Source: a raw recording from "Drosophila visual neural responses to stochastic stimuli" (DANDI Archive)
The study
The authors image neurons of the motion-detection circuit in the optic lobe of living fruit flies viewing visual stimuli. They alter ion channel expression in single cell types to ask how the timing of excitatory and inhibitory inputs relates to the speed tuning of the direction-selective T4 and T5 cells.

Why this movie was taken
It is one of many raw recordings collected to measure response dynamics of individual cell types; it was not picked for what it shows and may be uneventful. This is a female control fly (Tm3_GC6f), no manipulation listed. Tm3 neurons, excitatory inputs to T4, express GCaMP6f, brighter when calcium rises. One two-photon fluorescence panel (930 nm excitation), 512 by 254 pixels after 2x enlargement; scale not recorded, orientation may be rotated or mirrored. Raw frames 949-1728 of 10105, 4 averaged per frame, so fast changes are blurred: 195 frames, about 0.31 s apart, 0 to 59.69 s (assuming 13 Hz; the series header says 3 Hz). Frames appear already motion-corrected (possible black margins, jumps), with 1 px smoothing, fixed contrast and no bleaching correction. Stripes or uniform flicker are probably stray stimulus light. Stimulus identity and times are not stored; no structures are labelled.

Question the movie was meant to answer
How does calcium in unmanipulated Tm3 neurons vary over time during a visual stimulation session, and where in the field?

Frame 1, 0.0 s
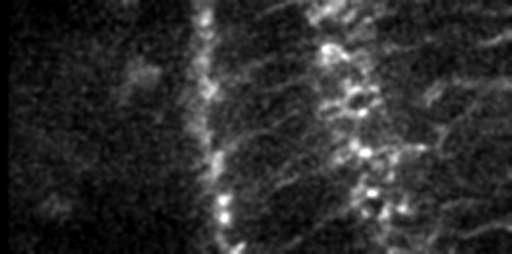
These Tm3 neurons carry brightness-increment (ON) signals through the medulla, the columnar neuropil where motion detection begins. In other work, light hyperpolarises lamina neuron L1 and lowers the glutamate reaching Tm3 dendrites in layers M1 and M5; Tm3's ON selectivity needs glutamate-gated and GABA-gated chloride channels together, so relief from L1 alone is probably too simple [PMC6845231]. Depolarised Tm3 terminals in M9 to M10 excite T4 dendrites, most likely with acetylcholine [PMC5435463]. How quickly Tm3 rises and decays helps shape T4 speed tuning, and this control recording probes those normal dynamics.

The Tm3 arbors occupy two layers here, a narrow beaded strip and a broader, clumped band, linked by thin oblique neurites that probably run along the columns. In the broad band, bright varicosities ring dark centres, probably where Tm3 branches surround unlabelled processes within a column. Which layer is M9 to M10 is uncertain without landmarks; the neurites continuing beyond the broad band show that it is not the end of the cells in that direction.

GCaMP6f is brightest in a few varicosities and dim in the connecting neurites. One frame cannot separate raised calcium from greater indicator or membrane density, so this is only the starting pattern; whether Tm3 is at rest or responding remains unknown.

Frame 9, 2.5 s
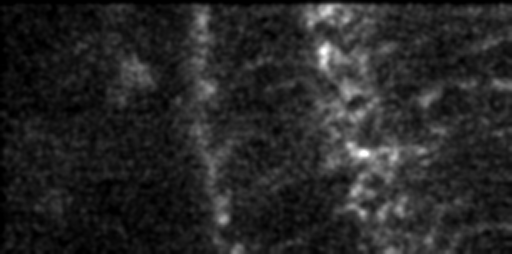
Tm3 calcium is probably falling, mainly in the narrow layer. Its beads lose about 45% of their signal between 0 and 2.5 s, with a pause near 1.2 s, while the broad band loses only about 15%: one varicosity stays bright while several around the dark centres fade.

A decline over seconds is slower than GCaMP6f usually decays, so calcium itself is probably being drawn down as pumps and exchangers outpace entry. Tm3 is known to respond transiently to light steps [PMC6845231], so waning drive during a continuing stimulus is one explanation. Another is dimming: L1 would then depolarise and release more glutamate onto Tm3. The background haze flickers irregularly from frame to frame, so the fly is probably seeing changing light and neither cause can be chosen.

The tissue shifts slightly at 2.2 s and some neurites soften, but the beads, rings and neurites keep the same overall pattern, so a focal change is unlikely to explain the narrow layer's loss.

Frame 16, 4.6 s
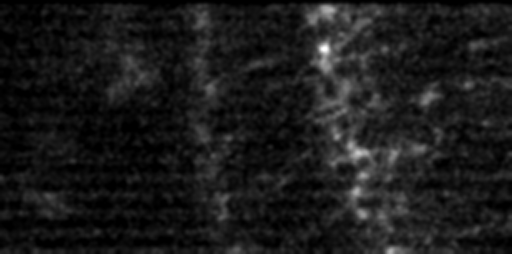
Tm3 calcium rebounds briefly, then falls into a low state as the visual drive probably stops. At 2.8 s both layers brighten within about 0.3 s, the narrow one by half and the broad band by a fifth. They hold until 3.4 s, drop at 3.7 s, and by 4.6 s the narrow layer has lost about 60% and the broad band about 40%. A depolarising input that opens calcium channels, followed by closure and clearance, could produce this fast rise and slower fall.

The fall follows a change in the stray light: irregular haze, which drops partway through the field at 2.8 s, gives way to regular, steady striping from 3.4 s. A fluctuating display giving way to a constant one would fit, although the stimulus is not recorded and no polarity can be assigned.

The one varicosity that remains bright still loses about a fifth, so it shares the fall. Different oblique neurites emerge beside the faded ring at 4.6 s, so a small focal change probably adds to the loss.

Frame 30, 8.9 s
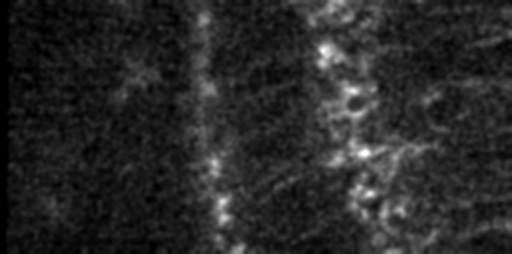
Tm3 calcium drifts down to a low level by 8.3 s, then rises across both layers. Within 0.3 s the narrow layer more than doubles and the broad band gains over half, and both are higher still by 8.9 s. Beads along the narrow layer recover together, and in the broad band varicosities around the dark centres and one at a neurite junction brighten strongly. The varicosity that stayed bright earlier rises too, by about a third. The diffuse patch beyond the narrow layer changes little, so gain is not raised everywhere.

Shared depolarisation of neighbouring Tm3 cells, opening calcium channels throughout their arbors, would explain this abrupt, two-layer rise; in deep layers it would promote acetylcholine release onto T4. The steady striping of the low state ends at 8.3 s, when the haze again drops partway through the field and becomes irregular, about one frame before the rise. Tm3 was also high under irregular haze before 3.4 s, which strengthens a response to fluctuating light, without showing its polarity.

The rings and a branching neurite sharpen and the oblique neurites seen at 4.6 s are lost, so focus may enlarge the rise.

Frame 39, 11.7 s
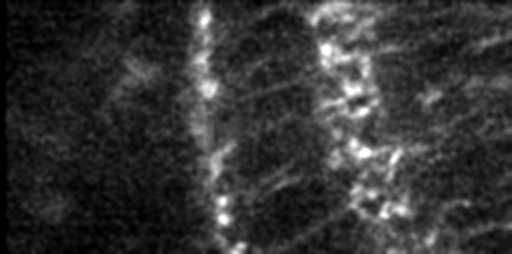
Tm3 calcium most likely dips and rebounds within the high state: both layers are bright at 9.8 s, dim by 10.5 s, then brighten again. The narrow layer's beads recover within about 0.3 s, by 10.8 s, and stay bright to 11.7 s. The broad band's varicosities regain strength more gradually, outlining two neighbouring dark centres.

This is good evidence for calcium. At 10.5 s the oblique neurites, ring outlines and diffuse patch remain recognisable while the beads fade, so defocus alone is an unlikely cause. A brief loss of excitatory drive would let calcium be cleared, and renewed depolarisation would reopen calcium channels across neighbouring cells. The narrow layer's lead could reflect local input or faster calcium handling, but one cycle cannot establish this.

The background haze keeps fluctuating. It is already bright across the field at 10.2 s, while Tm3 is falling, nearly absent at 10.5 s, and back at 10.8 s with the rebound. Calcium therefore does not simply follow the haze after a fixed delay, and no ON or OFF response can be assigned from it.

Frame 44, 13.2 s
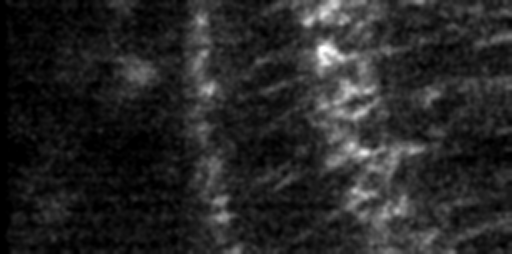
Calcium in the narrow Tm3 layer sags while the broad band mostly holds. Both drop at 12.0 s, but the narrow layer keeps falling and is down about 40% by 13.2 s, whereas the broad band stays near its 12.0 s level. Its varicosities look weaker at 13.2 s only because they smear; their total signal is unchanged, so this is movement or focus rather than calcium loss.

The haze is still fluctuating when the narrow layer starts to sag, so calcium there is probably declining during continued visual drive, in keeping with the transient responses reported for Tm3 [PMC6845231]. Thin processes with a high surface-to-volume ratio could clear calcium sooner, or the two layers could receive different local input. Sustained entry would keep the broad band up.

Different oblique neurites appear between the layers, so some focal change is present, but blur should have weakened both layers. One broad-band varicosity stays bright throughout.

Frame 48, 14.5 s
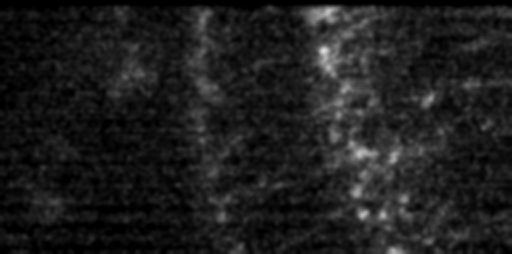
Tm3 calcium falls in both layers, reaching a low level by 14.5 s. The broad band's varicosities and ring outlines are bright and crisp at 13.5 s, and both layers then drop together from 13.8 s. The narrow layer loses about 40% over this second and the broad band about 30%. Their shared start does not repeat the narrow layer's earlier sag, weakening the idea that its arbors simply clear calcium faster.

Reduced excitatory drive, with pumps and exchangers removing calcium, would fit. The timing supports this: the irregular haze has ended by 13.2 s and regular striping is established at 13.5 s, just before the fall, as in the fall after 3.4 s. A constant display after a fluctuating one probably withdraws the drive.

The oblique neurites also fade and the tissue shifts, so focus may exaggerate the drop. A few varicosities farther along the broad band stay as sharp, bright points, so general blur is not the explanation; they may hold more indicator or residual calcium.

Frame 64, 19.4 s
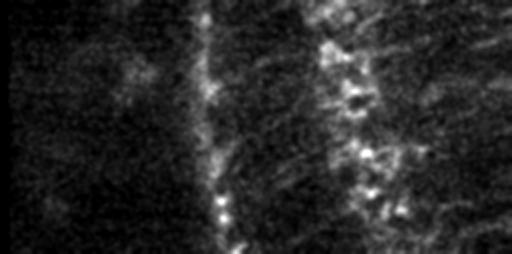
Tm3 neurons stay in a low-calcium state for about 3.5 s, then are probably depolarised again. Both layers drift slightly lower until 16.9 to 17.8 s, with the narrow layer barely visible, so pumps and exchangers meet little new calcium entry.

At 18.5 s varicosities in both layers brighten together, by 40 to 50% within 0.3 s. The isolated varicosity beyond the broad band keeps its position and stays within its earlier range, which favours calcium entry over refocusing. Both layers then climb steadily to 19.4 s. The broad band reaches half its rise slightly sooner, so the narrow layer does not lead and the idea that it handles calcium faster is weakened again.

The tissue shifts by 19.4 s, the isolated varicosity blurs, and different oblique neurites and a sharp ring emerge, so focus may add to the last part of the rise.

Regular striping lasts through the low state and gives way to irregular, partial-field haze at 18.5 s, with the rise. This repeats the transition near 8.3 s, so a change from constant to fluctuating light probably drives Tm3, although polarity remains unknown.

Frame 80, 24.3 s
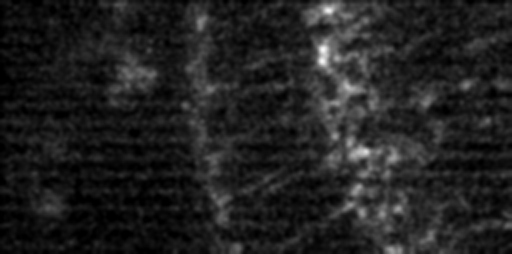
Tm3 calcium stays high until about 23.4 s, then falls in both layers together. The narrow layer peaks near 21.2 to 21.8 s, sags by 22.8 s, rebounds at 23.1 s and loses half its signal between 23.4 and 24.3 s; the broad band drops by about a third over the same time. Repeated or sustained depolarisation probably keeps calcium entry ahead of clearance until the drive ends. The earlier sag of the narrow layer is partly reversed, so it is not the start of the main fall.

The trigger is probably a stimulus change: the haze fluctuates to 23.1 s, and regular striping returns at 23.4 s, just before both layers fall, as near 3.4 and 13.5 s.

A focal shift complicates the high state from about 21.5 s: the persistently bright varicosity dims, the ring gives way to an attached neurite, and neighbouring varicosities brighten instead. By 24.3 s that varicosity has recovered while the rest of both layers has dimmed, and the oblique neurites and diffuse patch remain visible, so lower gain does not explain the fall.

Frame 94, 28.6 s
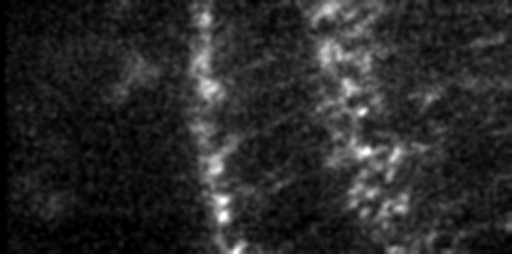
Tm3 neurons are probably depolarised together again after a low-calcium state of about 4 s. Both layers stay low through 28.0 s, leaving the narrow layer almost invisible, then brighten within about 0.6 s, too abruptly for slow drift. Neighbouring beads along the whole narrow layer rise about fourfold, while the broad band, which keeps more signal at rest, rises about 1.5-fold. Its brightest varicosity had dimmed by about a third with the rest, so it is not exempt from the cycle. The diffuse patch hardly changes, so this is not a general brightness increase. Calcium channels opening throughout the arbors would explain it, although the tissue shift and altered neurites mean focus may add something.

The major rises now fall near 8.6, 18.5 and 28.6 s, 10 s apart on the assumed clock, and each comes as steady striping gives way to irregular haze. That regularity favours a repeating visual drive over random movement. The stray light suggests about 5 s of fluctuating light alternating with about 5 s of constant light, rather than light and dark: the fluctuating phase swings both above and below the steady level. An ON cell that responds more to increments than to decrements could show a net calcium rise under such flicker, but polarity is unrecorded.

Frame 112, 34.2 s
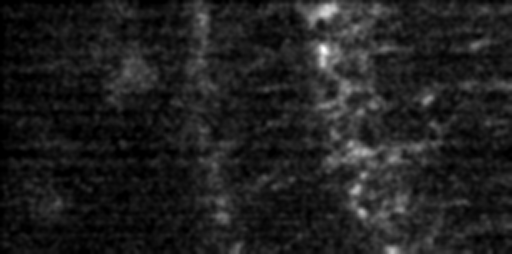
Tm3 calcium peaks in the narrow layer at 28.9 s, then sags there while the broad band mostly holds. The narrow layer loses about 40% by 31.7 s, while the broad band falls only about 10% and its varicosities and the oblique neurites stay visible, so uniform defocus is unlikely. This resembles the sag near 12 s and strengthens the idea of a layer difference during the high state: narrow-layer arbors may get more transient local input or clear calcium faster, while the broad band sustains entry.

The narrow layer partly recovers at 32.3 s, suggesting brief renewed drive, though different neurites come into view. Both layers hold until 33.5 s, then drop together and are low by 34.2 s, when the narrow layer is nearly lost but the diffuse patch remains. Closing channels and continued calcium clearance would fit, with the tissue shift perhaps exaggerating the drop.

Major falls now end near 4.5, 14.5, 24.3 and 34.2 s, matching the spacing of the rises. Irregular haze ends after 33.2 s and striping returns at 33.5 s, just before the fall, supporting a repeating stimulus of unknown polarity.

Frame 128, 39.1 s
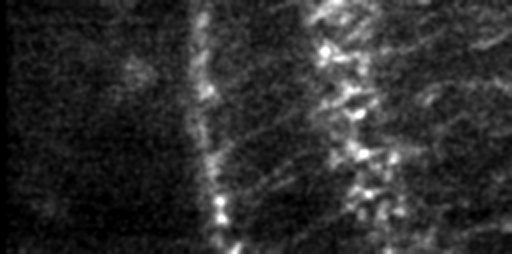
Tm3 neurons probably stay in a low-calcium state until 38.2 s, then depolarise together. During the trough, a slight lift around 36.6 s reverses and is little larger than the frame-to-frame flicker, so there is no clear sign of renewed calcium entry. By 39.1 s, within 0.9 s, beads along the whole narrow layer and varicosities around the broad band's dark centres brighten strongly. Neither layer visibly leads.

The isolated varicosity and diffuse patch change little, so gain is not raised everywhere. The oblique neurites reappear with this rise, as in earlier high phases. I had treated them mainly as a focus cue, but calcium entering the neurites themselves could also reveal them. The tissue does shift, and the persistently bright varicosity changes shape, so focus still contributes.

This rise came when the 10 s rhythm predicted, strengthening a repeating visual drive, although stimulus-locked movement by the fly could share that timing. The striping varies in strength during the trough, but the light stays steady overall; irregular haze resumes only at 38.5 s, the same frame in which both layers start to rise.

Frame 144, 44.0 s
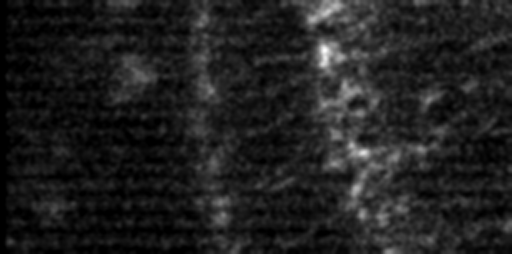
Tm3 calcium stays high for about 5 s, then falls sharply in both layers, with the main step between 43.7 and 44.0 s. This drop is the clearest case yet for calcium loss: the ring around one dark centre keeps its position and outline while its varicosities dim, and the diffuse patch and persistently bright varicosity remain, so defocus or lower gain explains it poorly. Calcium channels closing as excitatory drive ends, followed by clearance, would fit; the narrow layer loses about a third and the broad band a fifth within 0.3 s. In deep layers, acetylcholine release onto T4 should drop too.

During the high state the narrow layer sags more, to 41.8 s, and partly recovers at 42.5 s, much as at 32.3 s in the previous cycle. The broad band dips and recovers with it, so this is shared, probably following fluctuations in the stimulus, although stray light and movement could contribute.

The irregular haze fades after 43.1 s and striping returns before the fall. This arrives on the 10 s rhythm, further supporting a repeating visual drive of unrecorded polarity.

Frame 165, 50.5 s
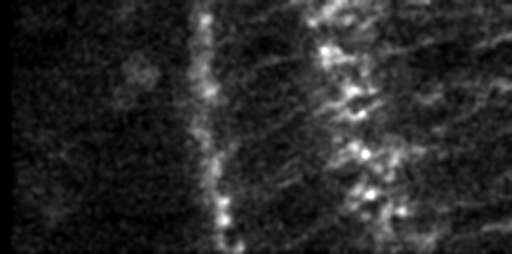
Tm3 neurons remain in their low-calcium state for about 4 s, then probably depolarise again on the 10 s rhythm. Both layers sink slightly after 44.0 s and stay dim to 48.3 s, suggesting that clearance meets little new calcium entry. A weak rise starts at 48.6 s, then builds over about 2 s, slower than the abrupt rise to 28.6 s. At 49.2 s one broad-band varicosity brightens sharply, a ring re-emerges, and two neighbouring narrow-layer beads gain modestly. By 50.5 s nearly the whole narrow layer and many broad-band varicosities are bright, as expected if calcium channels open throughout the arbors of neighbouring cells. The broad band reaches half its rise slightly sooner, so the layer difference, if real, belongs mainly to the sag within high states.

The diffuse patch changes little, arguing against higher gain, but the tissue shifts by 50.5 s and neurites sharpen, so focus may enlarge the later gain. Striping gives way to irregular haze by 48.6 s, as at earlier rises. The slower climb could reflect a different sequence of light changes this time. This fifth well-timed rise favours a repeating visual drive, though stimulus-locked movement could contribute and polarity remains unknown.

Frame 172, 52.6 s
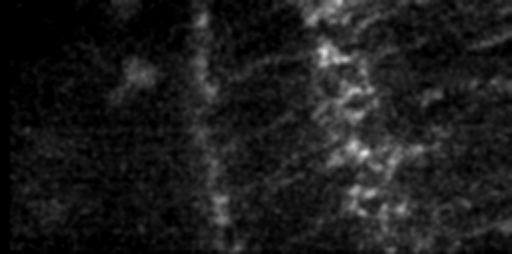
Tm3 calcium sags within the high state, more strongly in the narrow layer. Both layers fall together from 50.8 to 51.4 s, the narrow one by about 30% and the broad band by about 20%. The broad band then partly recovers while the narrow layer stays low, and both dip again at 52.6 s. A deeper narrow-layer sag also appeared near 12, 31 and 41.5 s, so the difference looks repeatable, though here it lies in depth rather than in which layer goes first. Narrow-layer arbors may receive more transient input, perhaps inhibition restricted to that layer, or clear calcium faster, while continued entry sustains the broad band.

The oblique neurites, ring outline and diffuse patch persist at 52.6 s, so simple defocus explains the loss poorly. The dip at 52.6 s rests on one frame, and the background haze falls with it. The haze is still fluctuating, so the visual drive has probably not ended.

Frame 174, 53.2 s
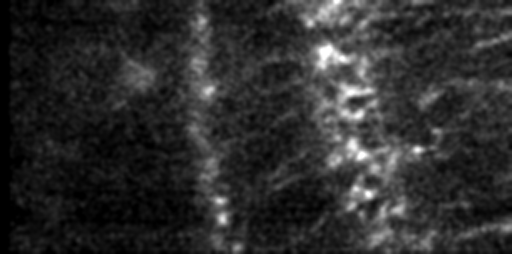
Tm3 calcium probably rebounds briefly in both layers within the high state. Both gain at 52.9 s, and by 53.2 s the varicosities around the broad band's dark centre and the persistently bright one are strong. The narrow layer recovers over the same two frames and by at least as large a fraction, about half, though it starts lower and ends below its earlier peak. Renewed depolarisation reopening calcium channels across the arbors would fit, and the shared timing argues against a drive restricted to one layer.

Partial recoveries were also seen at 32.3 and 42.5 s, but they come at different delays after their rises, so they probably follow light fluctuations that differ from cycle to cycle rather than a fixed stimulus feature. The background haze also returns at 52.9 s, but the varicosities gain more than their surroundings, so stray light is not enough. Focus contributes: the ring sharpens, and a different pair of neurites and a hooked process beyond the broad band emerge.

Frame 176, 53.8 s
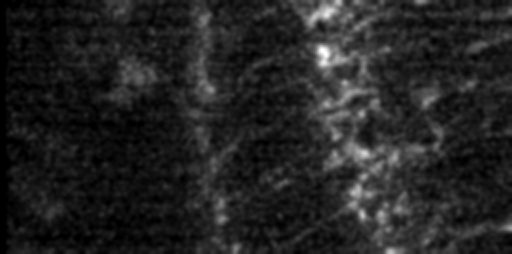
Tm3 calcium probably begins its main fall here, ending the brief rebound close to when the 10 s rhythm predicts. By 53.5 s the narrow layer's two brightest neighbouring beads have dimmed, and varicosities around the broad band's dark centre are somewhat weaker while their ring keeps its outline. That first step fits calcium channels closing as excitatory drive ends, with pumps and exchangers clearing what remains. Both layers drop within the same 0.3 s, so any layer difference lies in the earlier sag, not in this fall.

The further loss by 53.8 s is less secure. The ring gives way to thin, elongated processes, a larger dark gap opens beside it and different oblique neurites appear, so the plane has probably shifted. The persistently bright varicosity and diffuse patch remain, arguing against a general loss of gain. Background haze falls and striping returns at 53.5 s, as at earlier falls, supporting a stimulus-linked transition of unknown polarity.

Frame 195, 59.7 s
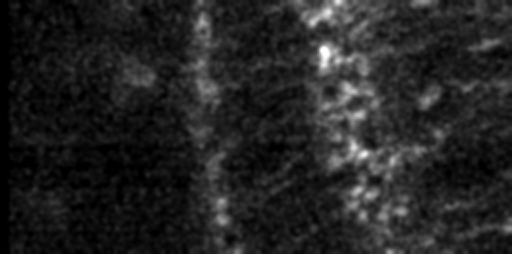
Tm3 neurons pass through another low-calcium state, then probably depolarise together on the 10 s rhythm. Both layers sink to a floor by about 56 s and stay there to 57.8 s, the narrow layer nearly disappearing, as little calcium enters to replace what is cleared. The persistently bright varicosity also dims, by about a third, as in earlier low states, so it probably holds some changing calcium on top of a high indicator level. By 58.8 s the beads along the narrow layer and varicosities around the broad band's dark centres brighten within about 1 s, with no visible leader, as expected if calcium channels open throughout neighbouring arbors. The narrow layer then sags by 59.7 s while the broad band holds.

The diffuse patch barely changes, arguing against higher gain. Focus contributes at 58.8 s, because the isolated varicosity blurs away; yet it returns at 59.7 s with both layers still well above the trough, which favours a real calcium rise.

Striping again gives way to irregular, partial-field haze. This sixth well-timed rise supports a repeating visual drive shared across both layers, although its polarity and the contribution of stimulus-locked movement remain unresolved.

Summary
Tm3 neurons carry brightness-increment signals through the medulla and excite T4. In other work, light lowers the glutamate that L1 releases onto Tm3, and ON selectivity depends on both glutamate-gated and GABA-gated chloride channels [PMC6845231]. Tm3 most likely excites T4 with acetylcholine [PMC5435463].

Here Tm3 calcium alternates between high and low states of about 5 s each in both labelled layers, with a period of 10 s on the assumed 13 Hz clock. The movie opens in a high state that declines by 4.5 s. Shared rises begin near 8.6, 18.5, 28.5, 38.5, 48.6 and 58.5 s, mostly completing within 1 to 2 s. Falls end near 14.5, 24.3, 34.2, 44.0 s and soon after 53.8 s. Each rise comes as the stray light changes from steady striping to irregular haze, and each fall follows the return to steady striping. The simplest explanation is a repeating visual drive, probably fluctuating light alternating with constant light, which opens calcium channels across neighbouring arbors, followed by closure and clearance. Other control recordings in this dataset show a similar 10 s alternation.

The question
The movie answers this well for the main cycle. Fluorescence is about 2.7-fold higher in high states in the narrow beaded layer, 1.8-fold in the broad band and about twofold in the neurites between them, against about 1.2-fold in the diffuse patch and isolated varicosity. On average the same structures are visible in both states, so focus cannot create the cycle, although movement distorts single steps, most clearly between 21.5 and 24 s. The 43.7 to 44.0 s fall is the best single case for calcium, because a ring keeps its outline as its varicosities dim. Smaller dips and rebounds within high states do not repeat from cycle to cycle. Stimulus identity, polarity and exact timing are missing, and frame averaging blurs fast kinetics. The fluctuating phase swings above and below the steady light level, so high calcium does not simply mean a brighter screen. An ON response, true time constants and the deep-layer identity cannot be established.

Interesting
First, Tm3 calcium is sustained for about 5 s while the light seems to fluctuate and drops when it seems to become constant. An ON-preferring cell that rectifies flicker could do this. I am confident of the timing, but only moderately of the cause. Recording the stimulus, and comparing flicker with steady steps of equal mean light, would test it.

Second, the narrow layer swings more and often sags more deeply within high states (near 12, 31, 41.5 and 52 s), but both layers then fall together. It may receive layer-specific inhibition, clear calcium faster or contain less static fluorescence. Another control fly shows a much stronger sag in its narrow layer, but a second recording from this fly does not, so my confidence is moderate to low. Faster imaging with a calcium-insensitive red marker, plus voltage imaging in each layer, would test this.

Third, one broad-band varicosity remains bright in every low state, yet dims by about a third each time. It could combine dense indicator with changing calcium, or be overlapping processes. I am fairly sure of the pattern, but unsure why. Sparse single-cell labelling with a ratiometric or lifetime calcium sensor would test it.

